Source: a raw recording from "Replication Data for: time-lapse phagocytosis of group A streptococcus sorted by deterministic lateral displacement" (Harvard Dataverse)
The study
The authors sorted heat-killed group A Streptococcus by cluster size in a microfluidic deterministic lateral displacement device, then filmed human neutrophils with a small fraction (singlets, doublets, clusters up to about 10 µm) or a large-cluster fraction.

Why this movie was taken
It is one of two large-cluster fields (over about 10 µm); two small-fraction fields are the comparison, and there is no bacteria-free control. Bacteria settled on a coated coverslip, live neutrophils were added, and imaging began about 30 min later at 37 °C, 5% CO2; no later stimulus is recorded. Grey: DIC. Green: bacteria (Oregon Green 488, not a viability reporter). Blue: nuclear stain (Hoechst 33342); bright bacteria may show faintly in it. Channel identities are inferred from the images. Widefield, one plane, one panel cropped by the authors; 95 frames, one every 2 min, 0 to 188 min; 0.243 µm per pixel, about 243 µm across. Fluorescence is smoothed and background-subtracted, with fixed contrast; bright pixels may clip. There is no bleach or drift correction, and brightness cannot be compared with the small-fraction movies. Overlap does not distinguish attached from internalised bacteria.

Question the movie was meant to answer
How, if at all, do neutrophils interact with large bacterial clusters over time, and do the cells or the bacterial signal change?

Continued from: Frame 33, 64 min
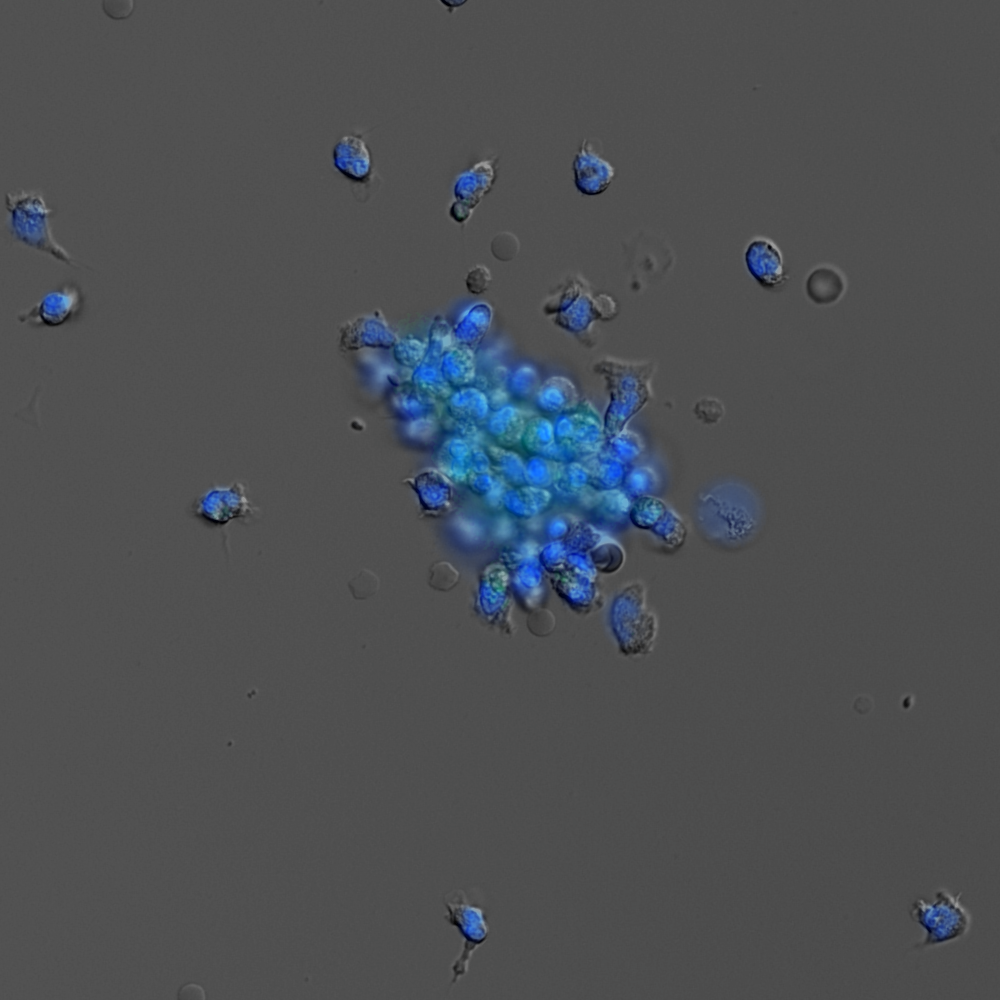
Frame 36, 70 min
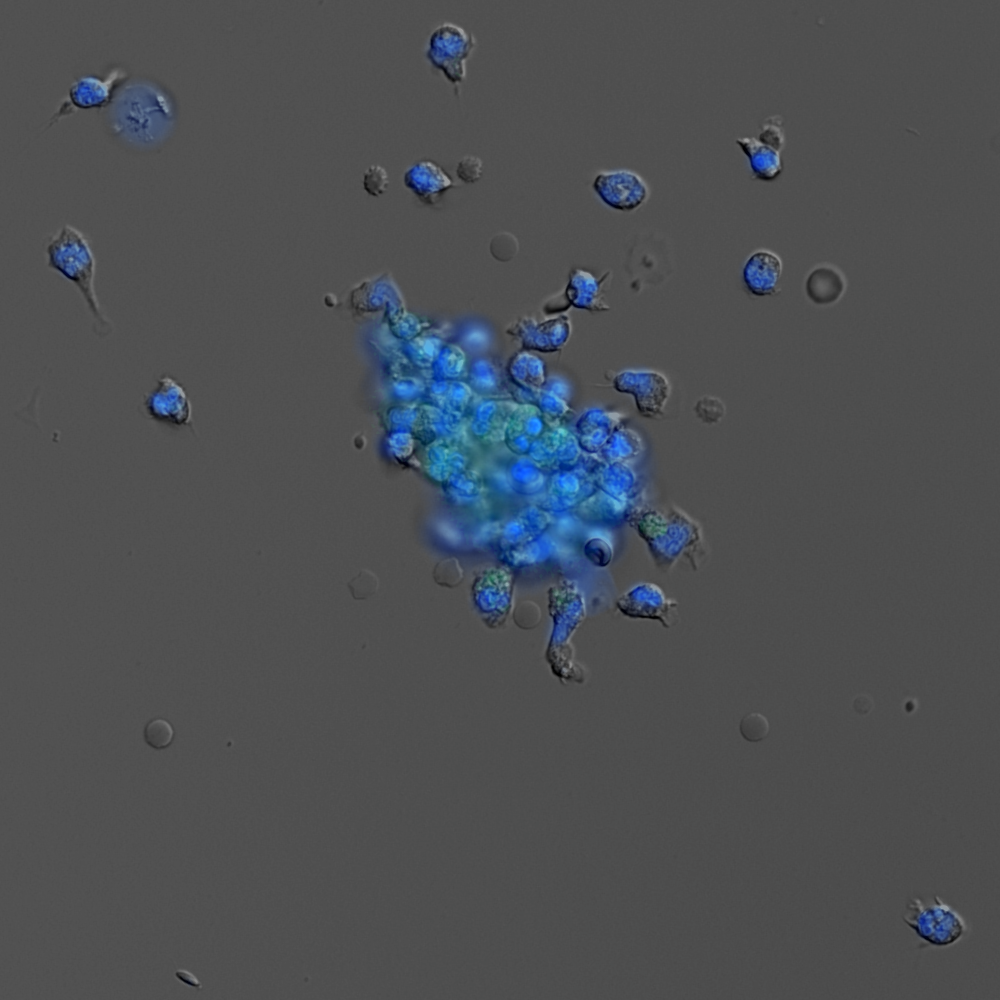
The neutrophils at the aggregate's rim are crawling outward while still attached, and some carry bacteria with them. At the lower right, a cell turns and spreads a broad front outward by 70 min, with its Oregon Green specks moving along in the granular region beside its nucleus. A speckled neighbour at the lower end stretches away from the pile. This favours bacteria held in or on individual cells over glow from the cluster, but attached bacteria remain possible. None of these carriers has clearly left.

Exchange continues. The right-flank neutrophil probably did detach by 66 min, meeting a free neutrophil above; the pair then approaches the aggregate again. The left-edge cell reaches out at 68 min and lies against the pile at 70 min.

The swollen Hoechst-positive body crosses above the aggregate to the upper left at up to about 35 µm/min, supporting passive drift of a dead cell. A new faint Hoechst haze at the lower right edge may be dispersing chromatin or an out-of-focus nucleus; no strands are evident.

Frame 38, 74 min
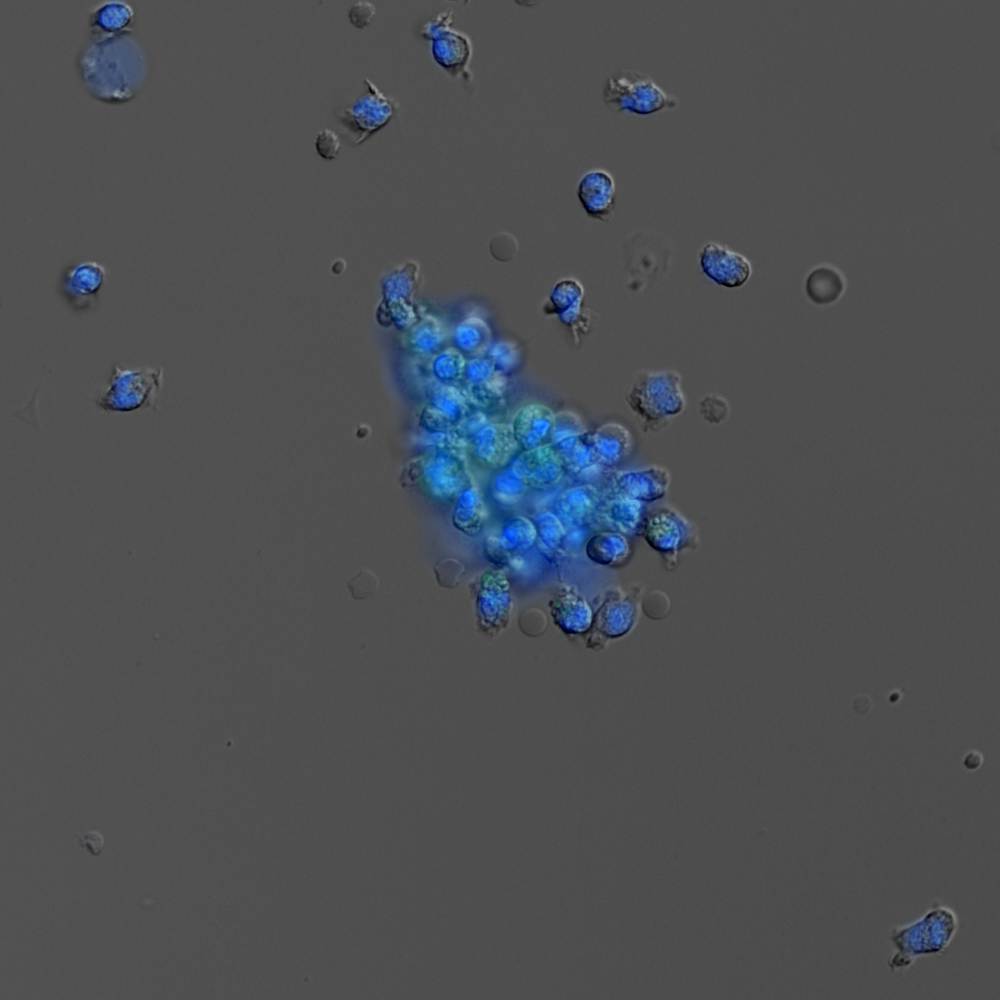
The neutrophils at the lower rim are retracting their outward reach rather than dispersing. The speckled cell at the lower right is still stretched at 72 min, then rounds up beside the pile by 74 min. Its speckled neighbour below shortens by 72 min and is met there by a free neutrophil. Both keep Oregon Green specks through these shape changes, consistent with firm retention inside or on the cell. Myosin contraction against remaining adhesions could drive the recoil.

Recruitment continues: the nearer cell of the upper-right pair lies against the aggregate at 72 min and is no longer separate by 74 min, so it probably joined. Its partner then extends a front toward the pile. The left margin draws inward by several micrometres, perhaps through cell traction, though focus also changes.

The swollen Hoechst-positive body slows to a few micrometres per minute and stays against a neutrophil as both move upward. The neutrophil may be pulling it, possibly while sampling a dead cell, but shared flow remains possible; engulfment is not seen.

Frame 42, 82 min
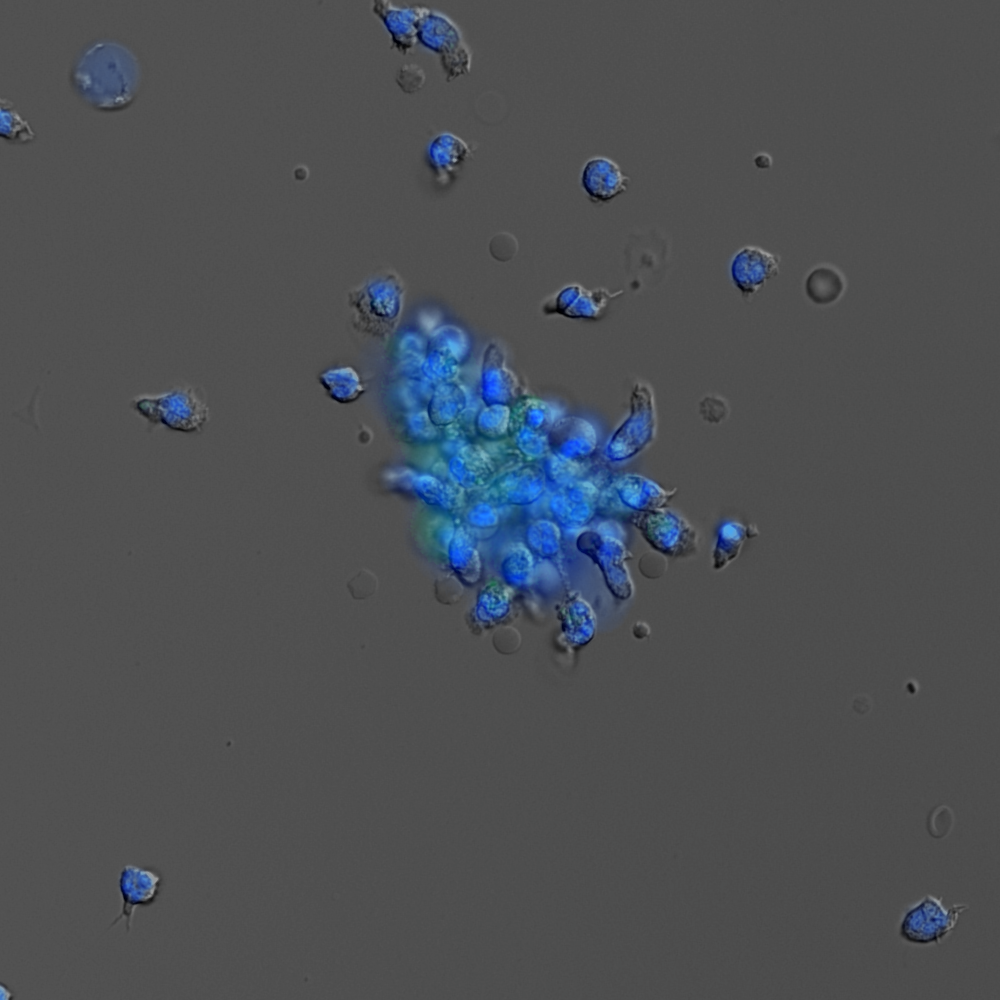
The neutrophils keep feeding the aggregate and reworking its rim. Recruitment gains a good track: one neutrophil enters from the right at 76 min and covers roughly 70 µm by 82 min, ending near the speckled cell on the right flank. That persistence fits chemotaxis, though other newcomers wander. A neutrophil that lay clear of the right flank at 74 min is no longer separate by 76 min and probably rejoined, whereas the remaining partner of the upper-right pair stays free just above the pile. By 80 min an elongated cell on that flank reaches outward, perhaps the rejoined cell leaving again. The speckled cells at the lower end and right flank keep their Oregon Green, so retention continues.

Free neutrophils are becoming less mobile: about four in ten now keep their place over 2 min, against about one in eight in the first quarter of an hour.

Several smooth, pale, rounded cells with compact, off-centre nuclei become clear along the upper right flank from 76 to 80 min. They are probably neutrophils swelling or blebbing as they die, although focus may have revealed them; no DNA release is evident.

The swollen body barely moves after its neighbouring neutrophil departs by 76 min. Their contact was transient and did not end in engulfment.

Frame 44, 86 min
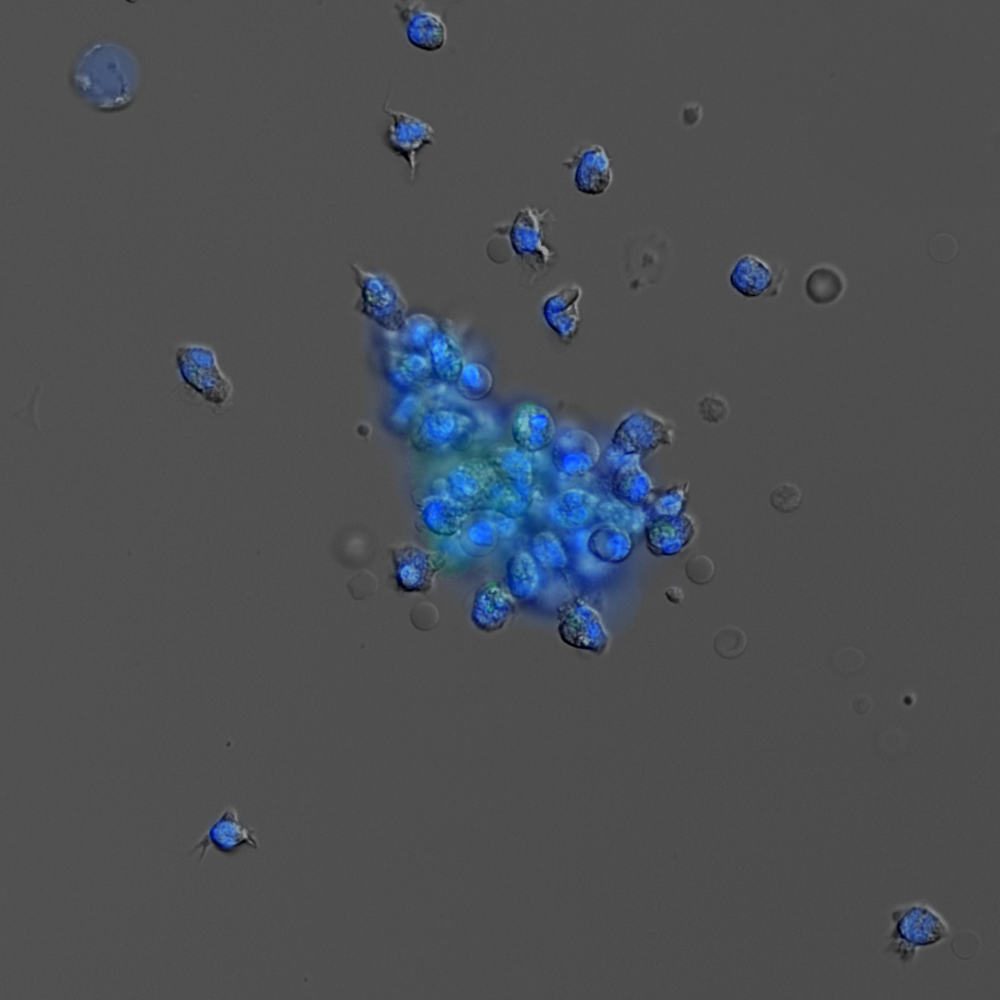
The neutrophils keep joining and reshaping the aggregate. The one that came in from the right is no longer separate by 84 min, and a small cell sits beside the speckled right-flank cell at 86 min, so it probably joined. On the left, a free neutrophil reaches the pile and a blurred body appears there at 84 min, as if climbing onto its neighbours. The upper-left neutrophil stretches by 86 min, its body against the pile and a tail pointing away.

The elongated upper-right cell does not leave: it shortens against the pile, repeating the earlier recoil. At the lower left, a ruffled neutrophil crawls outward, with Oregon Green at its contact with the pile. Bacterial material may help hold it there.

One rounded cell on the upper right flank now stands out with Oregon Green filling the cytoplasm beside a two-part nucleus. The same cell could be made out by about 74-78 min, so this is a lasting load and a strong uptake candidate, though surface bacteria remain possible. The large, pale cell beside it keeps its compact nucleus without rupturing. Similar smooth cells become clear elsewhere, probably swelling or newly in focus.

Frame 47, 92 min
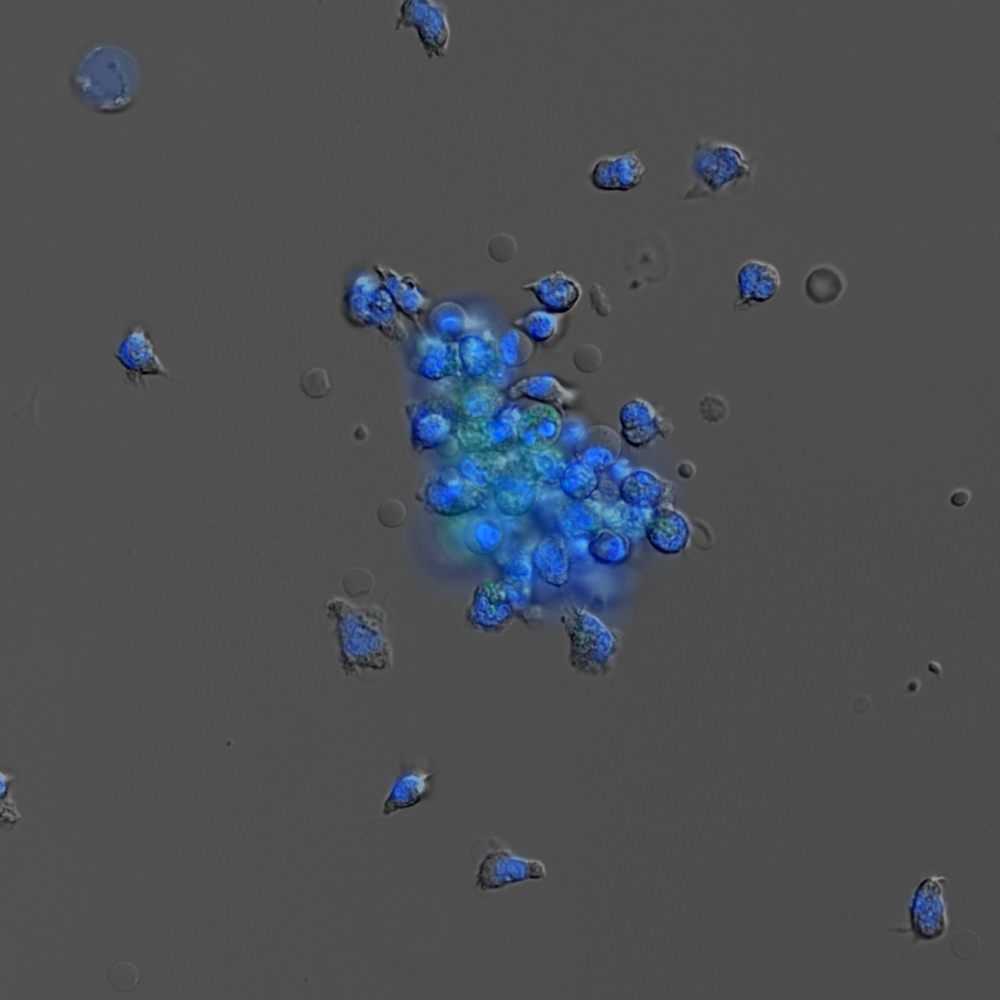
The neutrophils are leaving as well as joining, and one probably takes bacteria with it. The ruffled lower-left cell backs off step by step, stands clear by 90 min, and by 92 min lies flattened beyond the rim with a distinct Oregon Green speck. Its bacterial contact therefore did not hold it, and this is good evidence for dispersal, although the speck may be only attached.

Recruitment continues in the upper-right notch. A neutrophil wedges in at 88 min, and by 92 min one lies along the edge with two more close above; identities are uncertain because cells move far between frames. One cell below steadily closes about 35 µm on the aggregate, while others move away, so guidance is not uniform.

The Oregon Green-filled uptake candidate keeps its signal, and its nucleus still appears as two round bodies, as it has since about 78 min. Their persistence favours the lobes of a normal segmented nucleus over a cell condensing as it dies. The adjacent pale cell looks larger but shows no DNA release.

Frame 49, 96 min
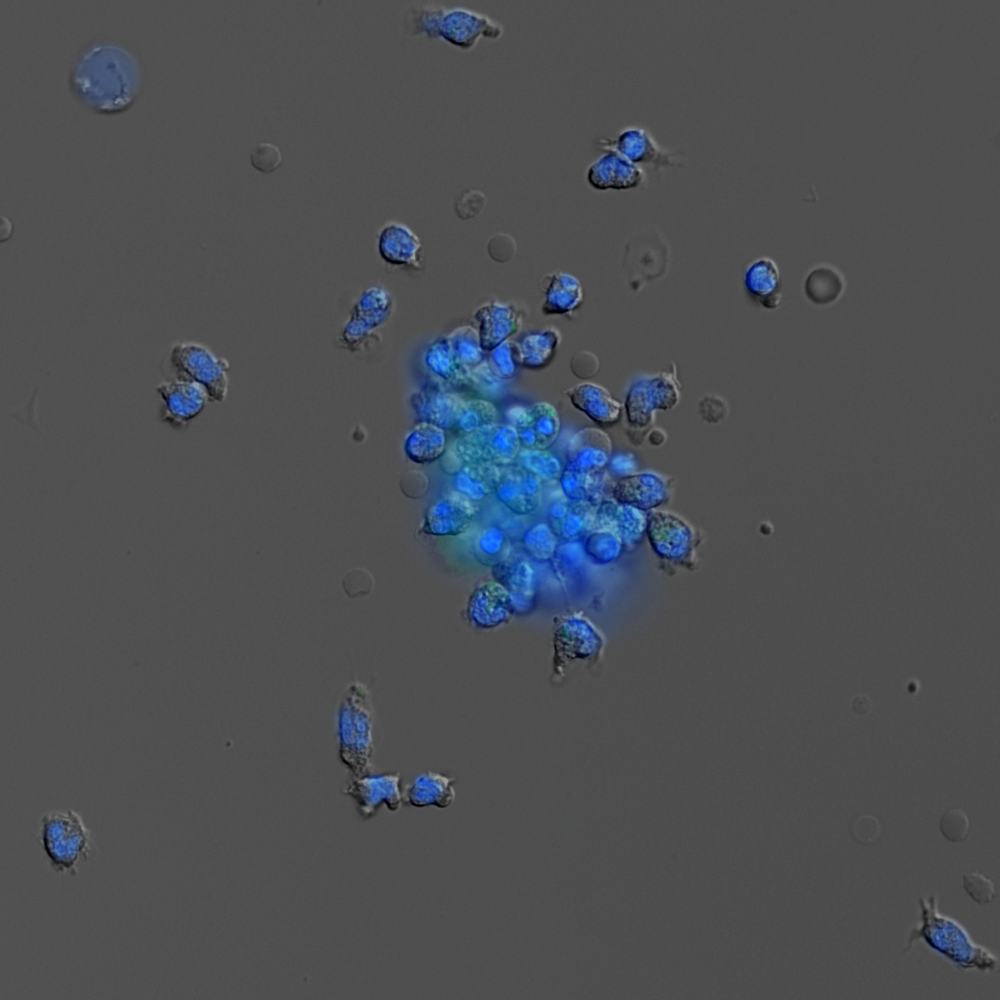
Neutrophils are leaving the aggregate as a group as well as singly. The knot at the upper left corner comes away by 94 min as about three ruffled cells with a clear gap behind them. Two remain nearby at 96 min, and the third may have reached the free neutrophil farther left, where a pair now sits. Adhesion there gave way quickly, though these cells may return.

The lower-left carrier crawls about 22 µm farther from where it was at 92 min, with an Oregon Green speck at the end facing the pile. This strengthens the case for dispersal, but a speck at the trailing end could be surface-held. It meets two other neutrophils, and the one that had been closing on the aggregate has stalled, weakening its case for guidance.

The speckled cell at the lower edge stays linked to the pile by a thin strand without clear Hoechst signal, probably a membrane tether rather than DNA. Upper-right cells keep trading places: one settles at the top with a small speck, while another edges outward. The uptake candidate keeps its signal and separate nuclear bodies.

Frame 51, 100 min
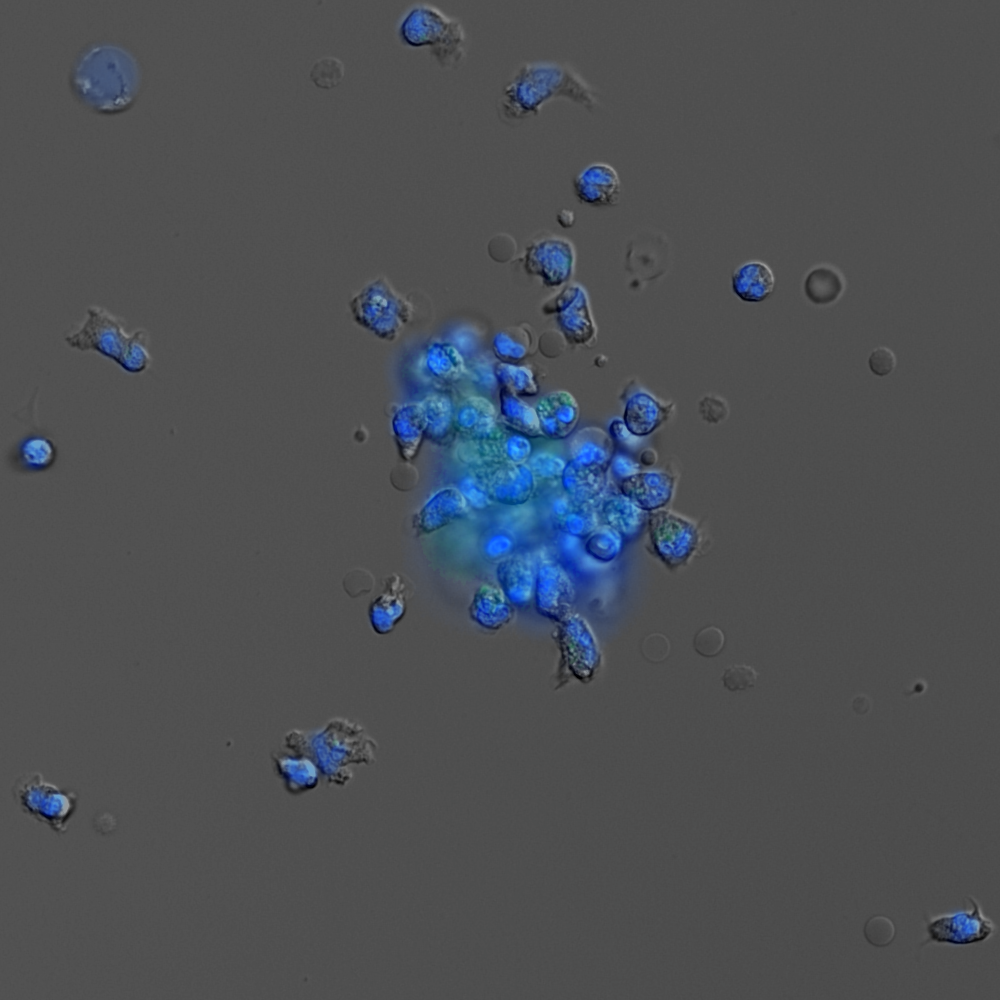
The neutrophils keep trading places at the rim, and a second cell probably carries bacteria away. The speck-bearing cell at the top detaches by 98 min and by 100 min stands about 20 µm off, with faint Oregon Green at its edge. Meanwhile neutrophils form a short file down the upper-right notch, ending against the uptake candidate, whose signal now resolves into granules packed beside its round nuclear bodies. That looks more like bacteria in phagosomes than a surface coat, but one plane cannot settle it.

At the lower edge, the tethered speckled cell regains broad contact as a neighbour stretches out to meet it, so the linked cell had not escaped. One neutrophil from the lower group heads for the aggregate, closing about 13 µm after 98 min. It shows no speck, whereas the Oregon Green speck stays with a broad cell in the lower group, so this is probably a companion and the lower-left carrier remains outside, supporting dispersal over a few cell lengths.

The left-hand pair separates by 98 min, again showing that contacts away from the bacteria are brief.

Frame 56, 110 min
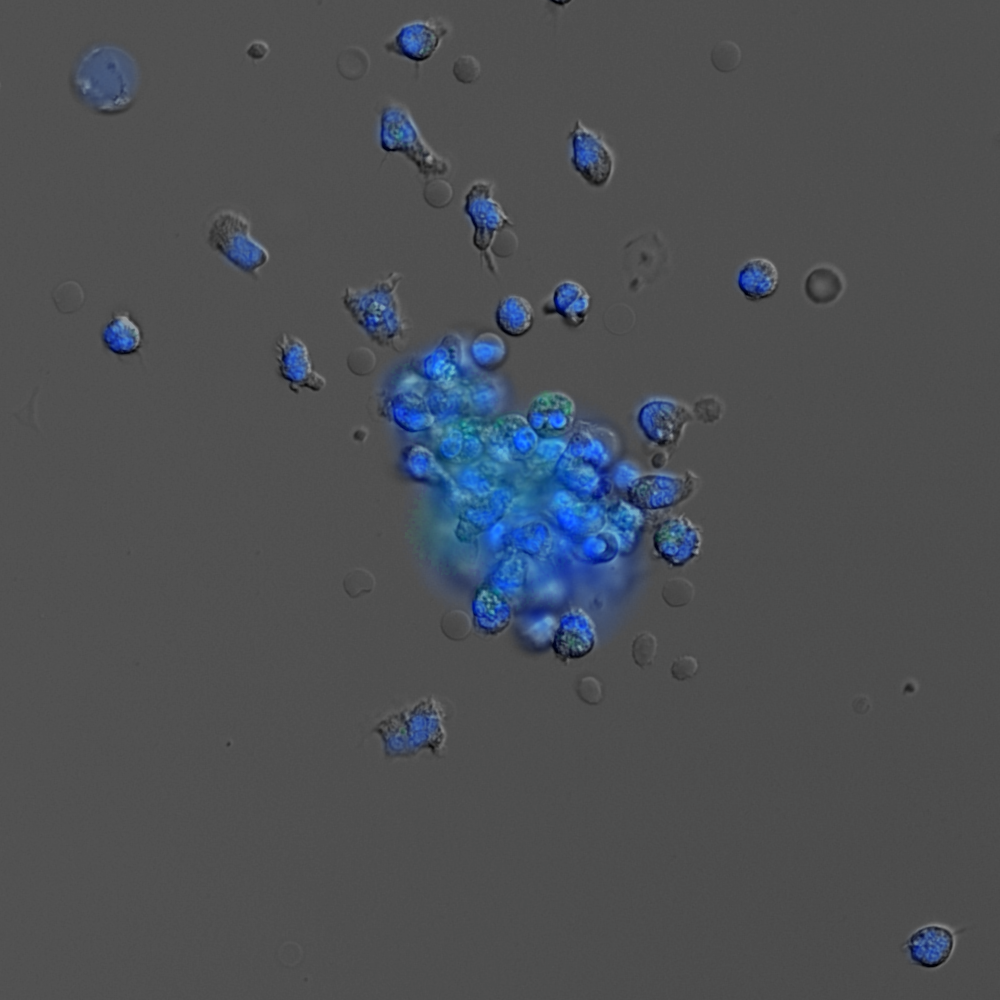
The neutrophils are now leaving the upper side of the aggregate faster than they visibly join it, and one gives the clearest case yet for carrying bacteria away. The speck-bearing cell crawls from just above the aggregate to about 48 µm from where it was at 100 min, with Oregon Green at its rear at 104-108 min. Bacteria swept back to the uropod on the surface or held in phagosomes would both look like this, but glow from the cluster would not.

The file in the upper-right notch breaks up as two cells move out after 106 min, one trailing a thin tail toward the pile. A spiky neutrophil also leaves the left flank. Recruitment has not stopped: a cell at the lower left touches the pile at 102 min and is no longer separate by 104 min.

The stretched speckled cell at the lower end again rounds up by 104 min, keeping its specks. The uptake candidate stays put, with granules around two round nuclear bodies; whether it is dying remains open.

